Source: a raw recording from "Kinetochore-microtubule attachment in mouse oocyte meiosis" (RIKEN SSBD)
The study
The authors ask how the stability of attachments between kinetochores and spindle microtubules is controlled in space and time during meiosis I in mouse oocytes, looking at Aurora B/C kinase, the phosphatase PP2A-B56, BubR1, Cdk1 and the stretching of bivalents (paired homologous chromosomes).

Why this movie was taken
It is one of a set of live recordings of oocytes expressing 3mEGFP-PP2A-B56ε, with or without monastrol (an inhibitor of the kinesin Eg5). The set was made to follow this phosphatase subunit in the two conditions. The file name contains "monastrol", but the set mixes conditions and this oocyte's treatment is not recorded. Left: confocal fluorescence, maximum projection of 25 planes 1 µm apart; green is the fusion, magenta is not named and marks chromosomes or kinetochores. Right: transmitted light, middle plane only. Field 30 µm; 45 frames about 15.1 min apart, 0 to 662.7 min; stage at the first frame not recorded. Five frames are missing and black. Whole-field jumps are probably re-centring. Smoothed, gamma 0.8, one fixed contrast per channel for this movie; bleaching uncorrected, so a weak channel may show mostly background. Projection hides depth.

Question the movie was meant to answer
Where is PP2A-B56ε relative to the magenta-marked structures, and does its level there change over time?

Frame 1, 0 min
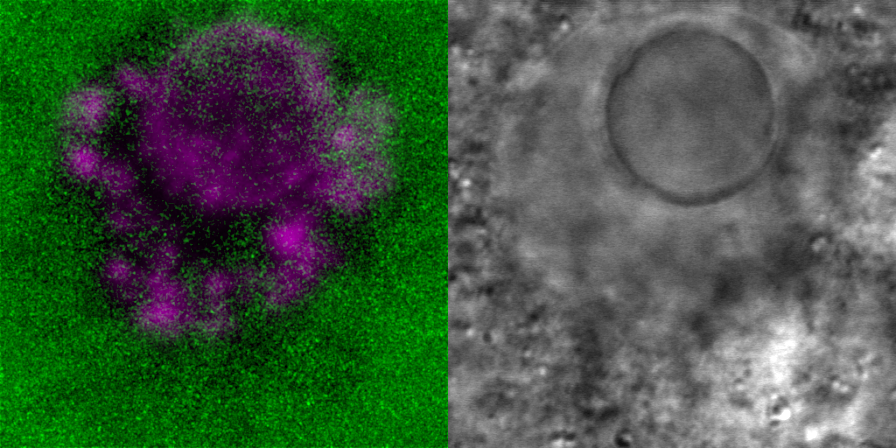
This is a mouse oocyte still held in prophase I, with its germinal vesicle (nucleus) intact. The nucleus appears as a smooth, granule-poor area within granular cytoplasm and holds one large, round nucleolus, about 11 µm across. The magenta marker lies in broad patches over and around the nucleolus and in clumps near the nuclear edge, which fits partly condensed chromatin better than discrete kinetochores. PP2A-B56ε is mainly cytoplasmic: its signal fills the surroundings and drops sharply over the nucleus, with no enrichment on the chromatin. The sparse speckle there is probably noise plus cytoplasm projected from above and below. The nuclear envelope therefore appears to keep most of this phosphatase away from the chromosomes.

Normally, rising Cdk1 activity breaks down the envelope, the bivalents condense, and microtubules build a spindle that captures their kinetochores over several hours. In other work, Aurora B/C phosphorylation destabilises these attachments, while PP2A-B56, recruited through BubR1, opposes it. The recording can test whether B56ε gathers on the chromosomes once it has access, and whether its level then changes. If this oocyte received monastrol, Eg5 inhibition should block spindle bipolarity and reduce bivalent stretching, but nothing here reveals the treatment.

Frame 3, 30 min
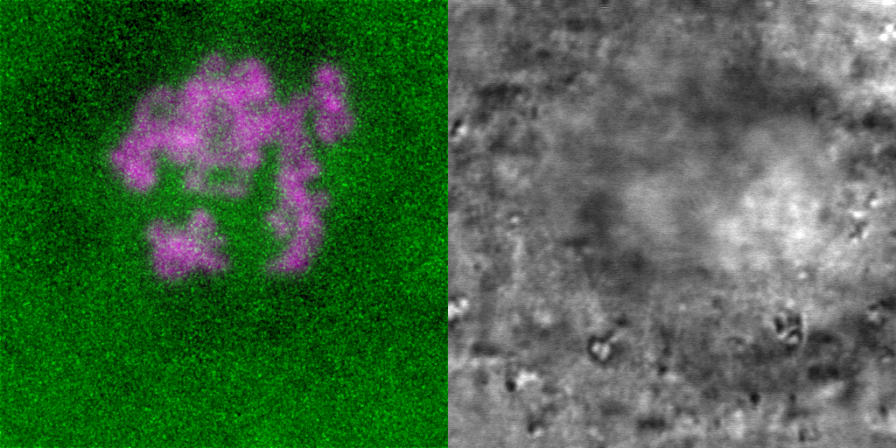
The oocyte has resumed meiosis: its germinal vesicle broke down between 15 and 30 min. At 15 min the nucleolus and a sharp stretch of nuclear edge were still visible and PP2A-B56ε was still kept out. By 30 min both structures are gone, granules are entering the formerly clear area, and the phosphatase fills the spaces between the chromosomes. Rising Cdk1 activity probably drove this by phosphorylating lamins, nuclear pores and nucleolar proteins.

The magenta-marked material has drawn together into compact, lobed clumps, which strengthens the reading that it is condensing chromatin. Some of it curves around a fainter centre, perhaps a trace of where it surrounded the nucleolus.

PP2A-B56ε signal now overlaps the clumps, so the chromosomes are accessible to it. Whether it is enriched there is uncertain, because projection adds cytoplasm above and below, and no discrete kinetochore foci stand out. The clumps show no bipolar arrangement yet, as expected this early with or without monastrol.

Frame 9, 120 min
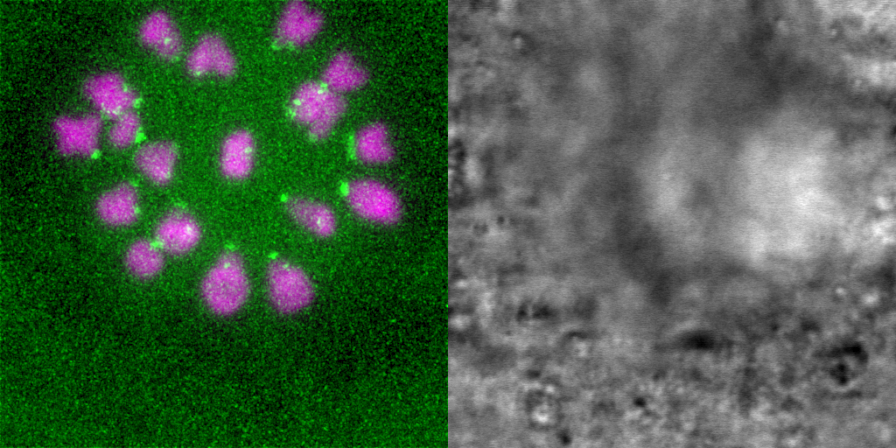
PP2A-B56ε loads onto the bivalents within 15 minutes: discrete foci absent at 30 min sit along the chromatin by 45 min, most likely at kinetochores or the centromeres beside them. BubR1, not imaged here, could recruit it, but in human mitotic cells the ε isoform sits mainly at centromeres, where Sgo2 marks its sites (PMC6398977), so shugoshin is an alternative. The diffuse pool remains, and the chromatin bodies show no general enrichment, so the magenta marker is labelling chromosomes.

The clumps meanwhile resolve into separate, compact bivalents by 75 min (about 18 distinguishable now, of the 20 expected). They move outward into a ring, probably a projected shell, around a granule-poor zone, with little rearrangement after 90 min. Many foci face inward, some with two or more on the same side of a bivalent, suggesting that both homologues' kinetochores are pulled toward a central microtubule mass while the arms are pushed outward. A monopolar, monastrol-type spindle would do this, but so could the early microtubule ball of a normal oocyte.

Individual foci look smaller than at 45 min, but their combined area is essentially unchanged, so clusters of kinetochores coming apart explain this better than loss of the phosphatase.

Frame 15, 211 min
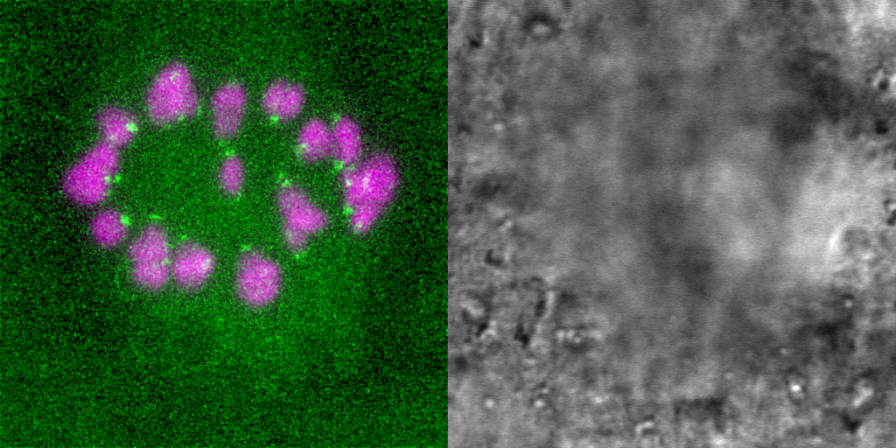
The bivalents remain unaligned about three hours after envelope breakdown, but their arrangement flattens. The roughly 23 by 21 µm ring narrows across one axis to about 17 µm, mostly between 151 and 166 min, while its other axis barely changes. The shell may be collapsing toward the prometaphase belt known from normal oocytes, or it may simply be tilting or settling in depth; projection cannot separate these.

PP2A-B56ε foci persist, mostly on inward faces. Several V- or heart-shaped bivalents point both focus-bearing ends inward, strengthening the idea that both homologues' kinetochores are pulled toward a central microtubule mass. At 211 min, a small central bivalent and a neighbour carry foci at opposite ends, perhaps early opposing tension or just a different viewing angle.

Foci hold nearly constant strength through 166 min, so recruitment is sustained for two hours. By 211 min their combined signal is about a quarter lower, while the diffuse pool around the chromosomes and the chromatin signal have not fallen. Bleaching therefore does not explain the drop; early release or a change in viewing depth could. Neither a bipolar spindle nor monopolarity is established, so the treatment stays open.

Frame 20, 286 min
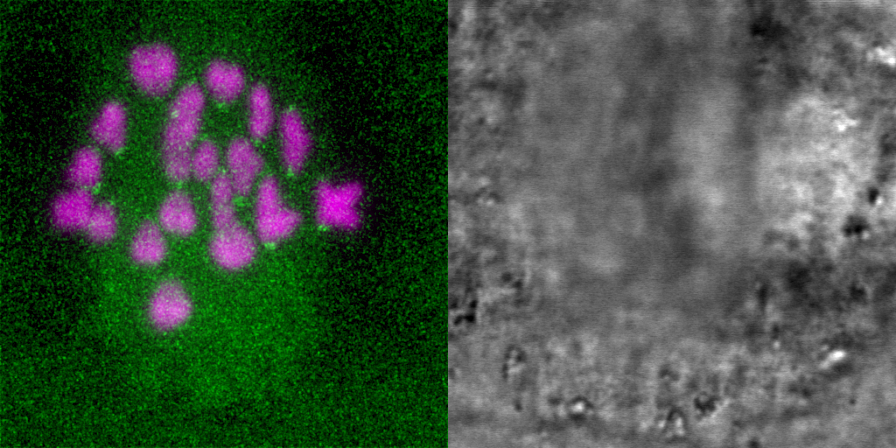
The bivalents are probably coming under opposing pulls from a bipolarising spindle, but they have not congressed to a plate. The ring gives way from 226 min as bivalents occupy its centre. By 256-271 min several are slender and roughly parallel, some with PP2A-B56ε foci at opposite ends, as expected if homologous kinetochores are pulled apart. The granule-poor zone and diffuse phosphatase signal extend along that same axis, consistent with a spindle region. Bipolarity would argue against complete Eg5 inhibition, but no microtubules or poles are imaged, and rotation of a shell could also bring bivalents into the centre.

Chromosomes again span about 19 by 21 µm, so the earlier narrowing was not a lasting collapse into a belt. Rounded bivalents remain at both extremes of the axis, and a cross-shaped one lies off to the side.

The phosphatase is leaving its foci while this happens. They are still easy to see at 226-256 min but weaken in step, reaching about half their 166 min brightness by 286 min. The diffuse signal beside the chromosomes falls less, by about a third at 286 min and less before, and chromatin signal by only about a tenth. General dimming thus accounts for part of the decline but probably not all. Release as bivalents stretch and attachments mature is plausible, though neither tension nor attachment is measured here.

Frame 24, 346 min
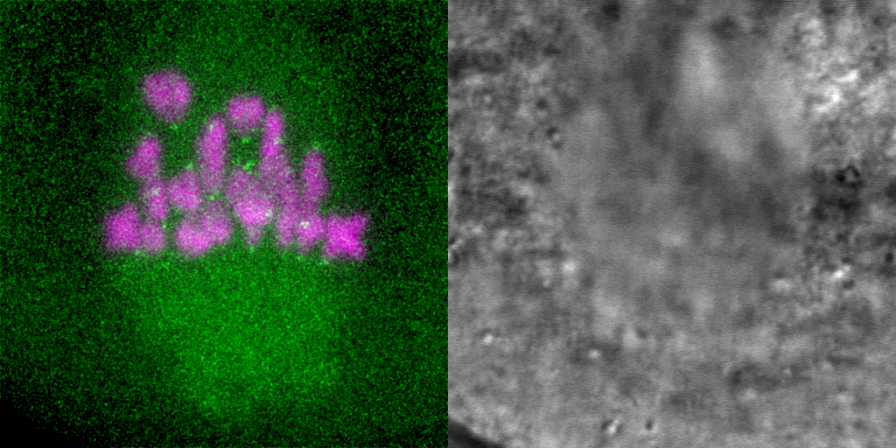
The bivalents are congressing, though one-sidedly and incompletely. The lone bivalent rejoins the group by 301 min. The chromosome array then shortens along the presumed spindle axis from about 19 to 13 µm by 316 min, with little further change, while its width falls less, from about 21 to 18 µm. By 346 min many bivalents form a nearly straight front that includes the cross-shaped one. Others extend several micrometres behind it, and two rounded bivalents still lag. Because slender bivalents remain parallel to the axis, opposing microtubule pulls are a better explanation than simple rotation of a shell.

Diffuse PP2A-B56ε fills a tapered zone beyond the front, probably one spindle half. The opposite side is much weaker, so symmetric bipolarity is still unproven and the treatment stays open.

PP2A-B56ε foci are clearer for a moment at 316 min, but otherwise stay near their 286 min strength, about half of that before 166 min, and some persist between bivalents at 346 min. The diffuse signal beside the chromosomes recovers over the same interval, so the low focal level is a lasting change and not just bleaching. Few foci mark the front's outer edge; kinetochore geometry or lower recruitment could explain that.

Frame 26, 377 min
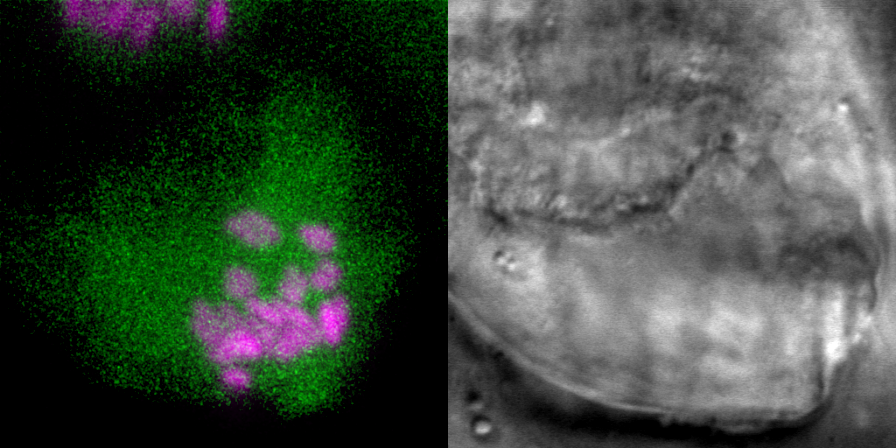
The oocyte has entered anaphase I and is extruding its first polar body, about 5.5 h after envelope breakdown. Between 346 and 361 min the single array splits into two chromosome sets across a continuous phosphatase-filled midzone. The gap grows from about 8 to 11 µm by 377 min as the cortical set enters a smoother bulge partly divided from granular cytoplasm by a furrow. By then the phosphatase bridge is broken: its signal fills the bulge but drops to a small fraction between the furrow and the egg's set, as the midzone narrows or is cut through. APC/C activation probably freed separase to cleave arm cohesin while Cdk1 activity fell. The two-way split shows that the spindle became functionally bipolar, arguing against sustained, complete Eg5 inhibition.

The PP2A-B56ε foci that remained at 346 min are missing from the visible chromosomes at 361 and 377 min, although diffuse signal at the chromosomes is as strong as before. That abrupt change suggests release at anaphase, perhaps with BubR1, more than bleaching; focus or depth may contribute.

Several chromosomes trail within the cortical set. With bivalents still scattered at 346 min, anaphase may have begun before complete alignment, although a brief alignment between frames could have been missed.

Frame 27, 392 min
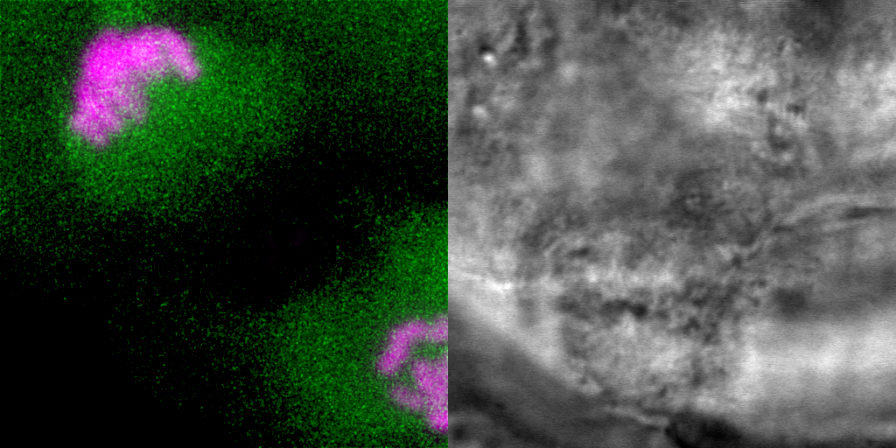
The oocyte is completing its first division. The two chromosome sets move much further apart, the gap widening from about 11 to 22 µm in 15 min, against about 3 µm in the previous interval. Midzone elongation plus polar body extrusion probably drives this, though rotation of the pair into the image plane could add to it. The field has shifted, but the set beside the smooth, membrane-bounded region is probably the polar body's and the other the egg's.

The egg's chromosomes have packed into a single crescent about 8 µm wide, and no stragglers lie in the visible gap, so the trailing chromosomes seen at 377 min probably caught up; part of the polar body set is out of view. The chromatin stays condensed.

Diffuse PP2A-B56ε surrounds each set, filling the egg crescent's hollow. The phosphatase-free gap that had opened by 377 min is now a broad band holding granular material. Signal close to nothing there, even in projection, makes ordinary egg cytoplasm unlikely; the band may be a forming cleft with folds or fragments of cell beside it. No clear phosphatase foci have returned to the chromosomes, supporting a loss that began at anaphase.

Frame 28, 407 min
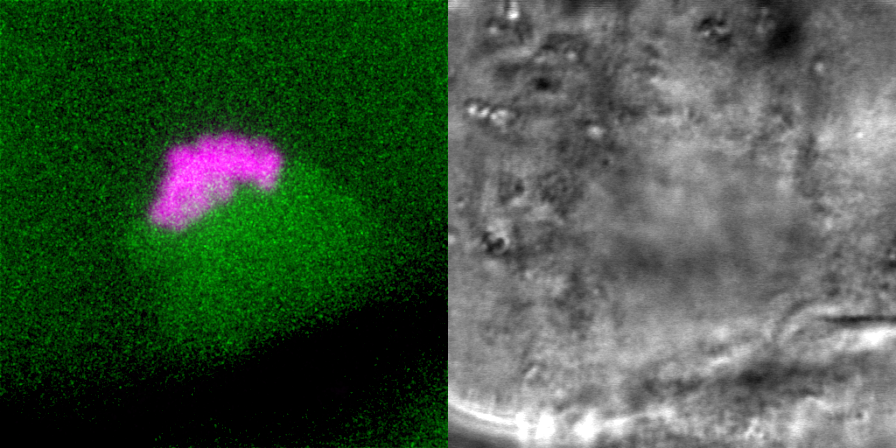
The egg now appears to be a separate cell from its polar body and is holding its chromosomes condensed, as expected between meiosis I and II. In mouse oocytes Cdk1 falls only briefly here, so no nucleus forms. The field has been re-centred, leaving the polar body set out of view. The egg's chromosomes remain one bent mass about 9 µm wide, with individual chromosomes hard to resolve.

Diffuse PP2A-B56ε is brightest on the crescent's hollow side, filling a granule-poor zone that reaches about 10 µm toward the polar body. This is probably remnant spindle, or microtubules starting to build the meiosis II spindle. It looks brighter than at 392 min, though depth could contribute. No kinetochore foci have returned.

Even in projection, almost no phosphatase signal fills the band beyond, which borders membrane folds. A cleft between the cells is the likeliest reading, though the band's far edge is not in view.

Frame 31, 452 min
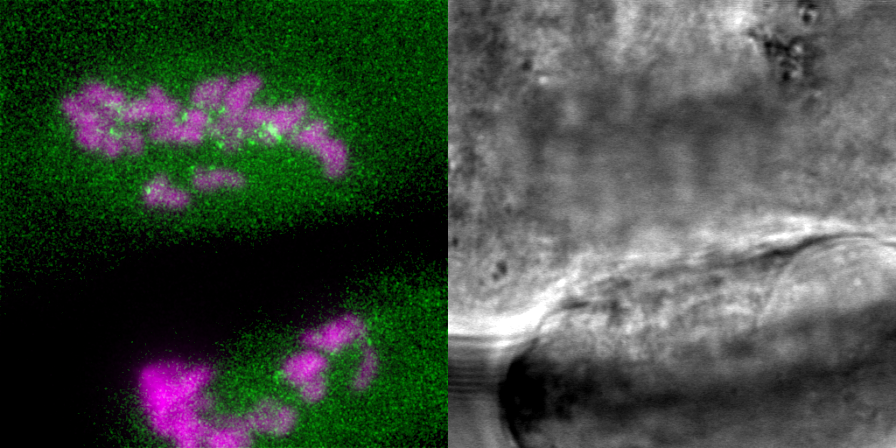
The egg is entering meiosis II, and PP2A-B56ε is returning to its chromosomes. The set is still compact at 422 min, but by 437 min it loosens into separate bodies carrying a few phosphatase foci. By 452 min the foci are brighter and more numerous, mostly along the array's midline. Their reappearance despite continued imaging shows that the loss at anaphase was reversible, not bleaching. Rising Cdk1 activity with renewed BubR1 or shugoshin binding could drive this; neither is imaged.

The array spreads from about 11 to 19 µm between 437 and 452 min, roughly parallel to the boundary between the cells, with two chromosomes off its polar-body side. The diffuse phosphatase zone now follows its length. Chromosomes probably surround an elongating meiosis II spindle with kinetochores facing inward, but a loose plate or a change in viewing angle is possible.

The polar body's chromosomes, back in view, also stay condensed, some separate with faint foci and others in a bright clump. A phosphatase-free band separates the two cells, but it is several micrometres wide and takes in folded, granular material and probably the polar body's own edge, so it is more than an empty cleft.

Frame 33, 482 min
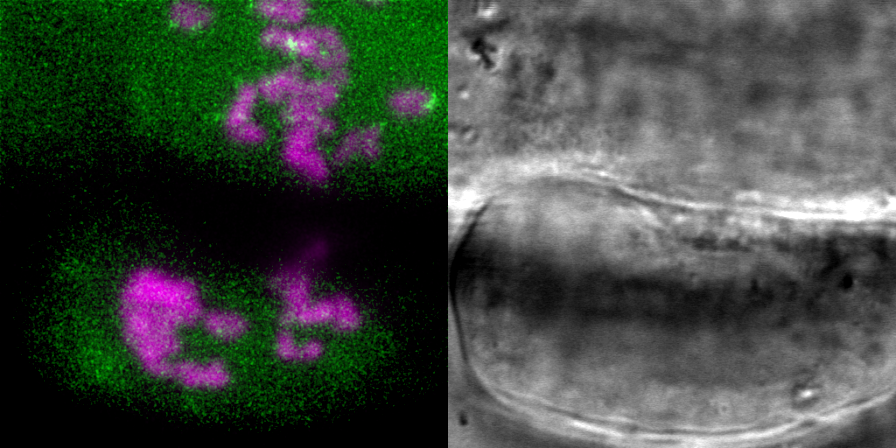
The egg's chromosomes are probably congressing on a meiosis II spindle lying parallel to the boundary with the polar body. At 467 min they disperse along and across the earlier array, and by 482 min most gather into an irregular band perpendicular to that boundary, 5-8 µm wide and running out of view. A few remain on either side, about 15 µm apart along the presumed spindle axis. Diffuse PP2A-B56ε extends beyond both faces of the band, as expected of two spindle halves, though rotation could exaggerate the rearrangement.

Some outlying chromosomes carry phosphatase foci on their outward, probably poleward sides. One such focus stays bright at 482 min while most of the band shows few foci. PP2A-B56 may decline as chromosomes align, but this is one frame and depth could hide foci.

The polar body's chromosomes stay condensed in two irregular groups without clear foci. Its rounded edge and some faint chromatin signal reach into the phosphatase-free band between the cells, so that band includes part of the polar body.

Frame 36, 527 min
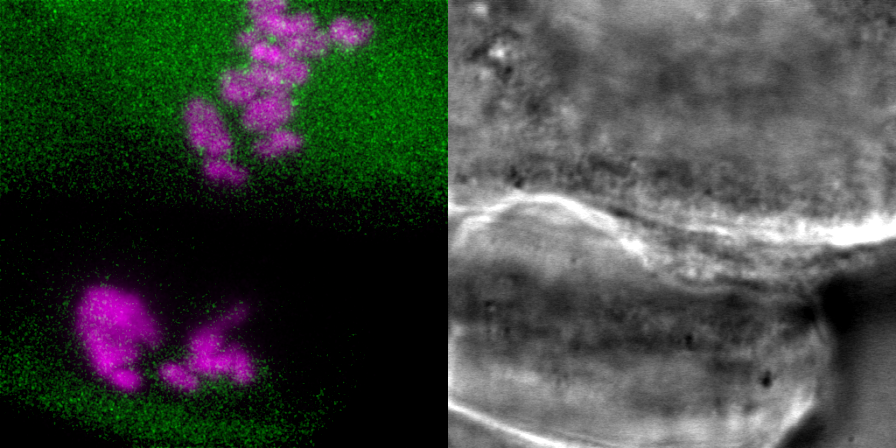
The egg's sister-chromatid pairs are now largely aligned on the meiosis II spindle. By 497 min the outliers seen at 482 min have joined the band or left view, and most chromosomes stay within a 5-7 µm band through 512 min. By 527 min the band tilts and loosens, with a few chromosomes displaced to either side. Spindle rotation or chromosome oscillation could explain this, so a stable metaphase II plate is not established.

Clear PP2A-B56ε foci become scarce after 482 min while the egg's diffuse signal stays strong, which argues against bleaching. Release as attachments mature, perhaps with BubR1, is plausible, though depth may hide foci.

The polar body's chromosomes stay separate from the egg's and pack into denser, smoother masses. Its diffuse phosphatase around them falls by more than half between 482 and 527 min, against about 15% in the egg, and persists mainly along its far side. Early degeneration could explain this; movement in depth fits less well, because the polar body's chromatin stays sharp. Its membrane and chromatin still extend into the phosphatase-free band.

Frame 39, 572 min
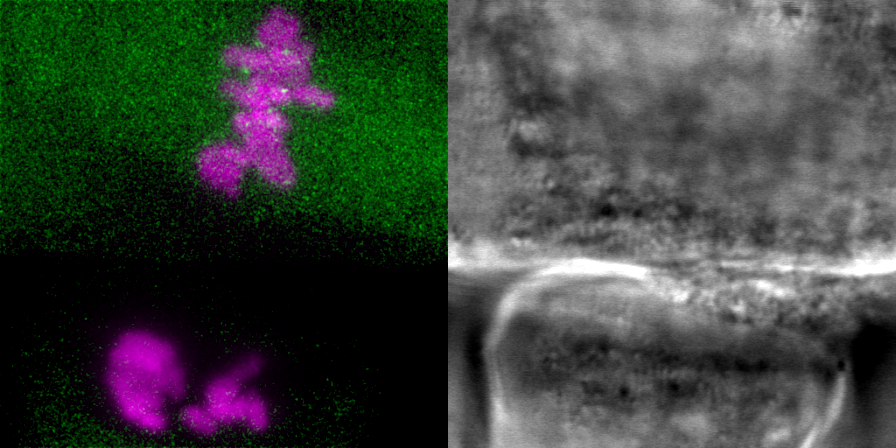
The egg is holding its sister-chromatid pairs in an irregular metaphase II-like plate. The pair displaced to one side at 527 min is back against the band by 542 min, so that loosening was brief. At 572 min a band about 12 µm long is in view, with a core 4-6 µm wide, still roughly perpendicular to the boundary with the polar body. One rounded cluster and an arm-like projection still stick out. Diffuse PP2A-B56ε flanks both faces, as expected of two spindle halves. No separation is visible, consistent with the metaphase II arrest known in mouse eggs, where Emi2 restrains APC/C.

A few small phosphatase foci lie within the plate at 542 and 572 min. The decline after 482 min was therefore incomplete; sparse foci may mark kinetochores that still retain B56ε.

The polar body's rounded edge is now clearer, and its chromatin remains in two smooth masses with little change. Its phosphatase keeps fading: signal around the chromatin, which is fully in view, falls to about a third of its 527 min level while the egg's changes little. The far-side rim also looks weaker, but the shifted field cuts off much of it.

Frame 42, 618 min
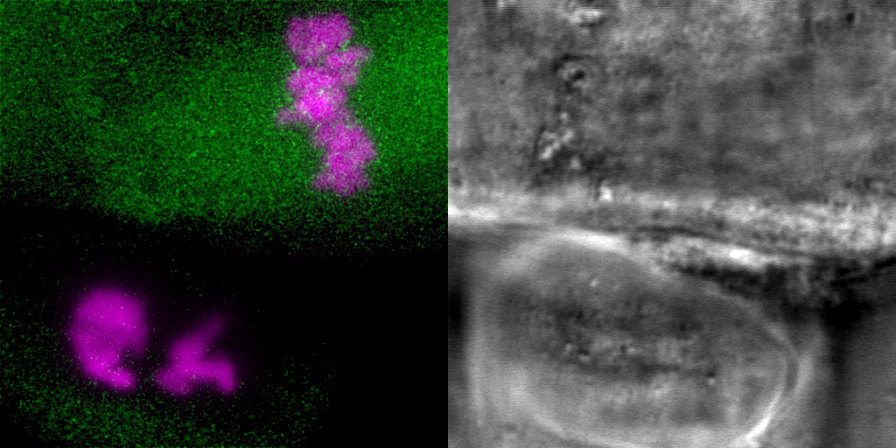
The egg is holding a metaphase II-like arrest, and its plate has tightened. The rounded cluster protruding at 572 min lies within the band by 587 min. The chromosomes then stay in a slightly bent plate about 12 µm long and mostly 4-5 µm thick; small projections come and go, consistent with oscillating chromosomes. No sister separation is visible, and diffuse PP2A-B56ε still flanks both faces.

Phosphatase foci on the plate stay few and weak. They vary from frame to frame around the level of 542-572 min without a further steady decline, so recruitment has settled at a low level; dim foci could still be lost in projection.

The plate shifts steadily along the cell boundary, about 7 µm relative to the polar body's chromatin. Granules in the egg shift in the same direction, so the cells are probably sliding or rolling against each other, perhaps with some spindle drift.

The polar body looks rounder, its chromatin unchanged. Its far-side phosphatase rim is back in view at 618 min but is about 40% dimmer than at 542 min, although the egg's diffuse signal has not fallen. The polar body's loss is therefore real and not only framing.

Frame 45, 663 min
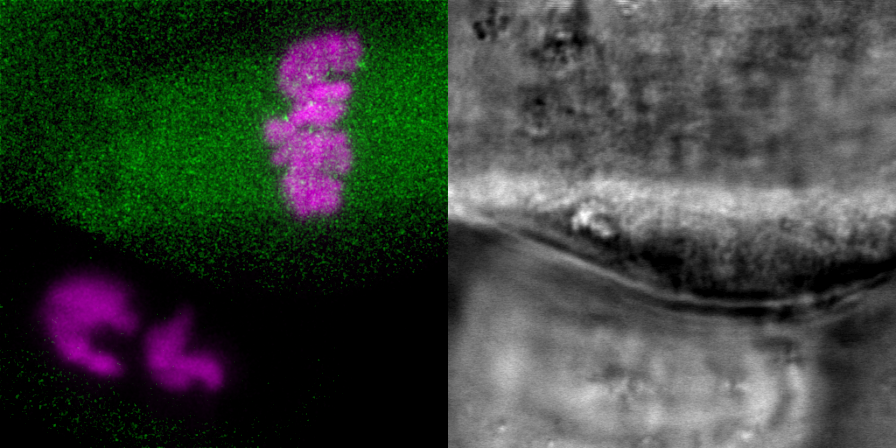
The egg ends the recording still in a metaphase II-like arrest. Its sister-chromatid pairs stay in a plate about 12 µm long and 4-5 µm thick, and only small projections change between frames. Diffuse PP2A-B56ε flanks both faces, tapering on the fully visible side like a spindle half. A few small phosphatase foci lie in or beside the plate at 633-663 min, so low kinetochore recruitment persists rather than declining to nothing.

The egg bulges about 2-3 µm toward the polar body, mostly by 633-648 min. Its phosphatase-filled edge advances with the membrane, so refocusing alone is unlikely. Chromatin-induced cortical actin could be responsible, but simple pressing of the cells or rotation would look similar. The earlier one-way slide does not continue.

The polar body's chromatin stays condensed, its larger mass opening into a hook. Its phosphatase falls almost to background; the chromatin signal dims only by about a quarter, so depth is at most part of the cause.

Overall, B56ε's discrete chromosome-associated pool builds after envelope breakdown, weakens to about half while bivalents biorient, vanishes at anaphase I, returns entering meiosis II, then falls to a low, steady level as chromosomes align. Bipolar division argues against sustained Eg5 block, though treatment remains unrecorded.

